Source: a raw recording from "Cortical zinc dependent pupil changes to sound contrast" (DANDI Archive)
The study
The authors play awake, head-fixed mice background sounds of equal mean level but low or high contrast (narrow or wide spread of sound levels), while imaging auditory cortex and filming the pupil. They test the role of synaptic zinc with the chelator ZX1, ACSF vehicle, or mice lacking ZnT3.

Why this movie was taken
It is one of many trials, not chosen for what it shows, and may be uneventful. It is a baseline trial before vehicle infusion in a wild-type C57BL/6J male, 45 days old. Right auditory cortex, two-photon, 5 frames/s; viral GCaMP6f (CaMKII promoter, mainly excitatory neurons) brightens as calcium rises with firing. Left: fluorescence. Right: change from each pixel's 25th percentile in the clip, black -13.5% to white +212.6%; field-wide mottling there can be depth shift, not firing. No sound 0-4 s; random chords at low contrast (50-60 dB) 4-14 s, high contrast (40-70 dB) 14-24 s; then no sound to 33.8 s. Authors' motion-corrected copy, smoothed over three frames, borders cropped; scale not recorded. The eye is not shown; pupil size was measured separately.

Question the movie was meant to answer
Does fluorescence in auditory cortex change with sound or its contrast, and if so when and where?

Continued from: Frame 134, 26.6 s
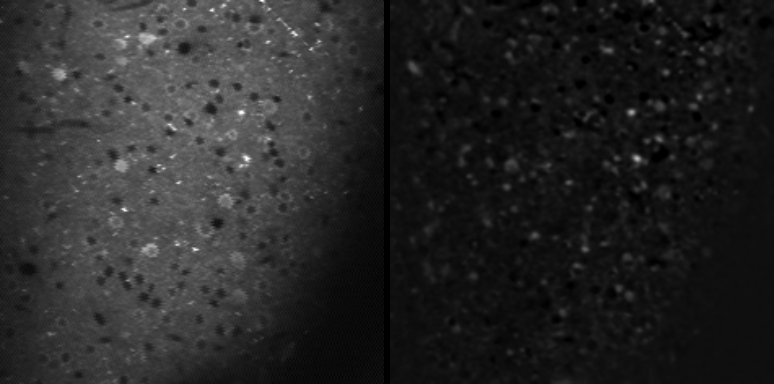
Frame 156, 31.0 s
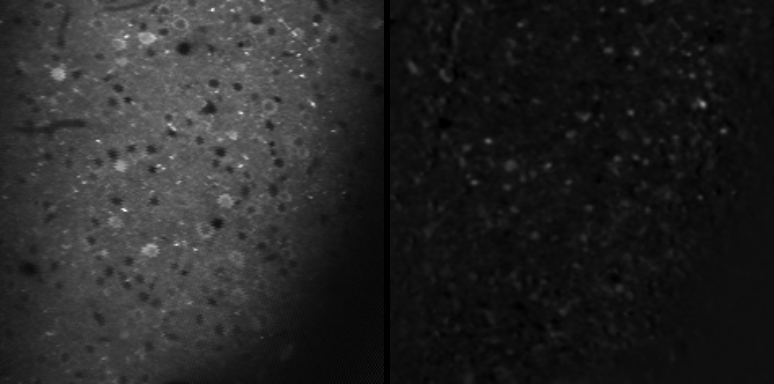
Two spots right of centre are probably clearing calcium in the silence 3 to 7 s after the chords ended. Both stay bright at 27.4 s, when the mottling around them weakens, and at 28.0 s, when much of the surrounding pattern again matches 26.6 s; they then fade gradually, the lower one slightly earlier, and are clearly dimmer by 29.6 s. They outlast several changes of depth, so depth contributed less to them than I suggested, and their brightening probably reflected local calcium, perhaps in small neurites. A short row of specks lower in the field strengthens at about 27.0-27.6 s, but the same row was visible at 25.0-25.8 s, so a recurring depth is as likely as an axonal or dendritic event.

The cortex jolts once more at 28.8 s: unlabelled bodies in the lower half fade and pale somata cross the plane, then the earlier pattern returns by 29.6 s. A jolt this late in silence further weakens any link to sound transitions. A spot near the right edge brightens by 31.0 s, with calcium and drift both possible. The field-wide glow stays within about 3% of its level in the first silence and dips with the jolt, so no delayed population response to sound offset appears.

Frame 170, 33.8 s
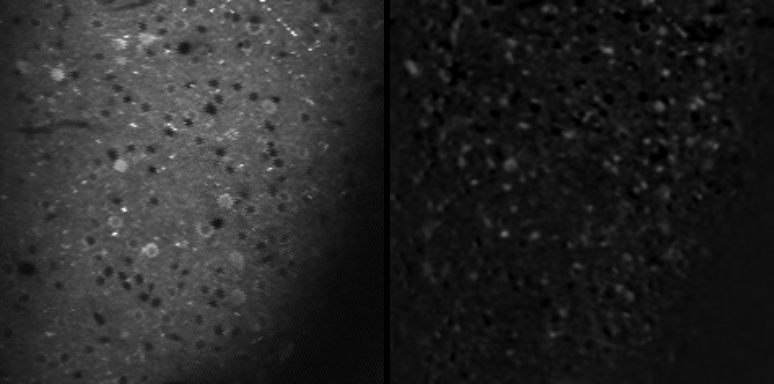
Neurites near the right edge have probably had a short calcium rise, about 8 s after the chords ended. The spot noted there at 31.0 s is a bright, elongated pair by 32.0-32.4 s, then slips back to about its 31.0 s level by 32.8 s. A second spot just below is the clearer case: it roughly doubles between 31.4 and 32.4 s and loses more than half of that gain over the next second while most surrounding cells hold still, which suits calcium clearance after brief spiking. The onset is less certain, because the cortex jolts around 31.4-32.0 s, disturbing first the upper field and then the middle and lower field.

From 33.4 s the tissue drifts again: by 33.8 s unlabelled bodies darken across the upper half and the beaded upper-right neurite sharpens as it did at 26.6 s, so its return probably reflects a recurring depth.

The field-wide glow ends near its level before the chords. It rose just after low-contrast onset, rose less after the switch to high contrast, faded during each sound, and did not rise at offset. The population probably responded to both transitions, while the few neurons and neurites that stood out did so in sound and in silence. One presentation with frequent movement cannot assign the second rise to contrast itself.

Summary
Excitatory neurons in auditory cortex receive sound-driven input through the thalamus and local circuits. When they spike, calcium enters and GCaMP6f brightens, fading over about a second after a short burst. The diffuse neuropil glow pools many neurons' processes, and here it moved with the sound. It rose briefly by about 5% in silence near 2.6-2.8 s. Just after low-contrast onset it climbed about 13% across the field, most in the upper half, held until 6.8 s and ebbed unevenly to about 4% by 12.6 s. After the switch to high contrast it rose again to about 11% at 15.8 s, and was back to its starting level by 22 s, before the chords ended. Few somata stood out: neurons at the left and upper left from 4.2 s, a neuron right of centre from 15.0 s, and one above it near 16.4 and 20.8 s. A dendrite near the upper right was active in silence by 4 s and again at 12-14 s. The tissue repeatedly changed depth. In the final silence, only scattered neurites showed likely events.

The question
Fluorescence probably does change with sound here. It rose across the field within about half a second of low-contrast onset, and rose again, less, over about 2 s after the switch to high contrast; there was no rise at offset. Depth shifts accompanied both, but shifts in silence came with changes of only a few percent, and closely matched depths at 15-16 and 19-20 s differ in glow, so most of both rises is probably calcium. Whether contrast itself matters is open: the first rise marks sound starting after silence, the second could reflect wider level swings, novelty, movement or arousal. Pupil size grew steadily, from 98% to over 150% of its resting mean, while the glow rose and fell twice, so slow arousal alone does not explain it. Single trials from four other wild-type mice varied: one rose around onset, switch and offset, two rose slightly around a low-to-high switch, and one with the reverse order did not rise at onset or switch.

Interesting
1. The population rise was field-wide while few somata stood out, and it faded during each sound. In visual cortex, neuropil responds more reliably than neighbouring cells (PMC5519560); adaptation and contrast gain control, in which higher contrast lowers gain in mouse auditory cortex (PMC6230796), could explain the fading, but only guesses are possible here. I am confident of the rises, less of their cause. Average many trials in both contrast orders, with neuropil and somata separated.

2. The upper-right dendrite stayed bright for about two seconds (12.0-14.0 s) with no attached soma in view, after an earlier bright spell that began in silence. It could carry back-propagating spikes or local dendritic spikes. I am moderately confident it is calcium, but have low confidence in its mechanism. Sparse labelling with fast imaging of soma and dendrite together would separate these, helped by a calcium-independent red marker.

3. The cortex jolted near all three sound transitions but also mid-sound and in silence, and it revisited similar depths. In other mice, sounds as quiet as 50 dB can trigger whisking, which comes with whole-body twitches (PMC13326863), so some jolts may be sound-evoked. I am confident of movement, not of its cause. Align running, face video and pupil with image displacement and neuropil across many trials, including silent ones.

